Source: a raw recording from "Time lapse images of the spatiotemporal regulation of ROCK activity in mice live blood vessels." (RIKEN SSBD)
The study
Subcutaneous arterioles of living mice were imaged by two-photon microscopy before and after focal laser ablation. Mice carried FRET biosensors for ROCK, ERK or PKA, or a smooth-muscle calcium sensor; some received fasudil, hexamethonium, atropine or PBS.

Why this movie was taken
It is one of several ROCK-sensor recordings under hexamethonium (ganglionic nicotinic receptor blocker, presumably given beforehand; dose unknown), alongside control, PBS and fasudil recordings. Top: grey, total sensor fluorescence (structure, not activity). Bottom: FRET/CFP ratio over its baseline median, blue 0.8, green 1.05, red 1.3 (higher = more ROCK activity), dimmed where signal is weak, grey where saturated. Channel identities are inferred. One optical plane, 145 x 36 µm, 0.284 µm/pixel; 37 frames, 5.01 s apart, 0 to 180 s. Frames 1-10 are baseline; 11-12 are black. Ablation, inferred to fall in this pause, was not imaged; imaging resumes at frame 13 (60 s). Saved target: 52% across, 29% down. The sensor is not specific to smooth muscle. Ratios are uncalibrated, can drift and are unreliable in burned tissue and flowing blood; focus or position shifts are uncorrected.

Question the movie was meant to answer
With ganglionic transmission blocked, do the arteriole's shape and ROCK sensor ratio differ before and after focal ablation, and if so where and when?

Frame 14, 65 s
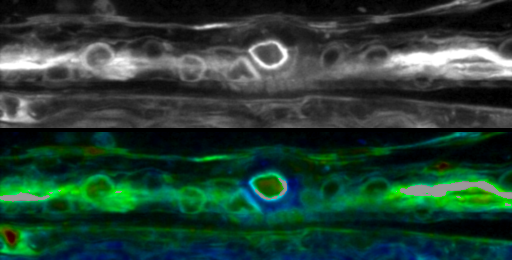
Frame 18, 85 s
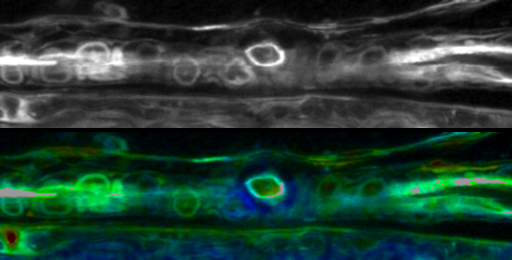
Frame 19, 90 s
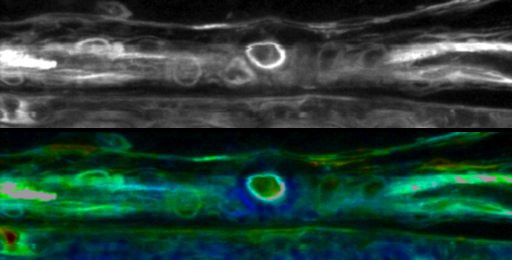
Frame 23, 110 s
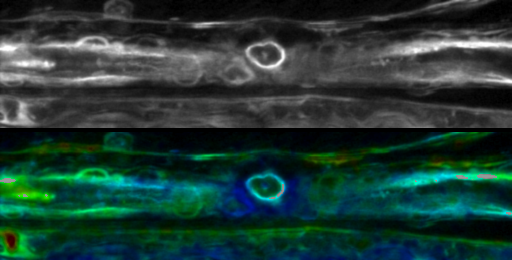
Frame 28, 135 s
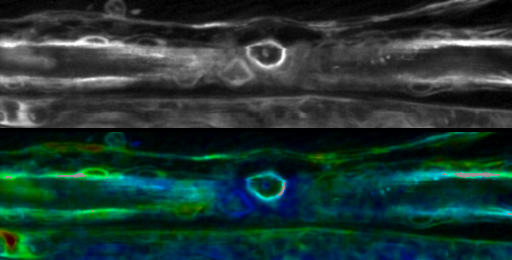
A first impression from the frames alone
Two segments similarly far from the wound relax about 20 s apart. Seen: both ends narrow by 60-65 s. One reopens gradually from about 70 s. The other stays closed to 85 s, then shows a gap abruptly at 90 s. The wound is near mid-field, so distance from injury alone does not explain the order. Inference: relaxation may be set by local muscle coupling, a nearby branch, upstream versus downstream pressure, or a critical opening pressure. The abrupt step may be partly a plane change, though the neighbouring vessel edge hardly moves.

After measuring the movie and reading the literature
One wounded arteriole reopens unevenly, timing uncertain
After a laser wound closes a small artery, the open channel reappears gradually on one side and later, suddenly, on the other, but the size of the delay depends on how opening is defined, and the surrounding tissue begins to move outward on both sides at nearly the same time.

The delay in this one movie cannot be given as 20 s. Tissue outside the vessel, which depends least on whether the plane crosses the lumen, starts moving outward on both sides within about a frame of each other, at 90-95 s. Against that, the lumen seen in the plane appears later on the left by a median of 5-30 s, depending on the threshold, over nine matched distances. At a middling threshold the left is at least three frames later at 5 of 9 distances and level at 3 of 9. A second measure gives lags from -22 to +31 s along the vessel, with 3 of 8 negative. My first reading, that the lag largely vanishes at equal distances, did not survive this sweep.

What is seen is a difference of style. The right end is still narrowing at 60-70 s, then its lumen widens steadily and the open wedge advances toward the wound. The left looks shut until 85 s and has a lumen about 29 px wide at 90 s. Tissue above and below the left vessel moves apart across this step, so it probably widened in truth. Yet before the step the plane grazes the left wall, showing rounded nuclei and muscle bands, and a bright body fills the outermost lumen. A single plane could therefore have produced part of the abruptness and part of the delay, and an axial shift is not excluded.

Some inequality between sides appears in four of five other movies; the fifth could not be scored. The earlier side differs among them, an untreated control is included, and in 5c the lag is only about one frame. So it is not specific to ganglionic block. A clear one-frame opening is seen in one of those four.

Cause is untested. Blood-cell streaks suggest the same flow sign in four movies while the earlier side differs, which weakly disfavours an upstream-first rule; the main movie's signal is small and reverses at one lag. Threshold reopening of a closed vessel is the nearest known idea (PMC12941644), and what remains new is only the two-sided comparison around one wound. The record does not mention it, and the source paper was not found. Fast volumes with known flow would decide.

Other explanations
The rivals overlap; likelihoods are for being the main cause.
1) Threshold reopening of a closed vessel, possibly as pressure returned to both sides at about f19 (about 20%). For: rapid left widening over about 15 um; tissue moves on both sides at f19-20. Against: no pressure or flow measured; 5 s sampling; right lumen regrows earlier.
2) Focus or plane change alone (about 12%). For: one plane, no z-stack, top tissue shifts on both sides at f19-20. Against: left tissue above and below moves in opposite directions, the wound stays within 0.1 px vertically, and the left vessel remains wide afterwards. An axial shift is not excluded.
3) Local muscle coupling, a branch or wall heterogeneity (about 8%). Not testable here.
4) Upstream side opens first (about 4%). Streak asymmetry has the same sign in main (9/10 frames), 5c (8/10), 8f (10/10) and control (18/20), while the earlier side is right in main and 5c, left in 8f and control. Against that test: main is 0.67 +/- 0.23 and reverses at the 3-line lag (1/10 positive), scan direction is unrecorded, the control's scan differs, and 10c and PBS gave no baseline direction.
5) Side-specific ROCK activity (about 1%). Median hue shifts toward lower ratio on both sides and more on the right, but depends on plane.

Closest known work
PMC12941644 (opened in part) is nearest: a review of critical closing pressure in which arterioles close and reopen at a threshold, and vascular beds reopen sequentially. Same: threshold-like opening. Differs: clinical theory across beds, not two sides of one wound. What is left as new is only an unequal time course on two sides of one laser wound, unproven in three dimensions.
PMC11406265 (opened in part): two-photon injury of brain capillaries with acute and chronic upstream constriction. Same: laser injury and constriction. Differs: vessel type, times, no two-sided comparison in the passages read.
PMC9481242 (opened in part): optogenetic local arteriole constriction and recovery. Differs: light-driven, no wound.
PMC7383902 (opened in part): intravital biosensor review; passages found do not treat vasospasm.
PMC7431600 (not opened; abstract): connexins and conducted constriction, a lead only.

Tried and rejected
Rejected my first reading that the lag mostly disappears at matched distance: the threshold sweep shows it depends on the threshold. Rejected my first statement that right-hand tissue does not move at the step: above the right vessel it does. Rejected a single fixed lag and a sideways stage drift as the whole cause. Upstream-first as a rule: disfavoured only, not excluded. A first streak autocorrelation was dominated by wall residue and replaced. The valley threshold is unreliable in 8f and PBS, where folds in the closed wall read as lumen. Excerpting: pauses hide the ablation and early constriction. Projection: none, a single plane is itself the main hazard. Averaging and clipping: column averaging, smoothing, gamma 0.7 and saturation in closed walls affect the exact opening frame. Not run: z-stack, pressure, calcium, gap-junction block (not in the data).

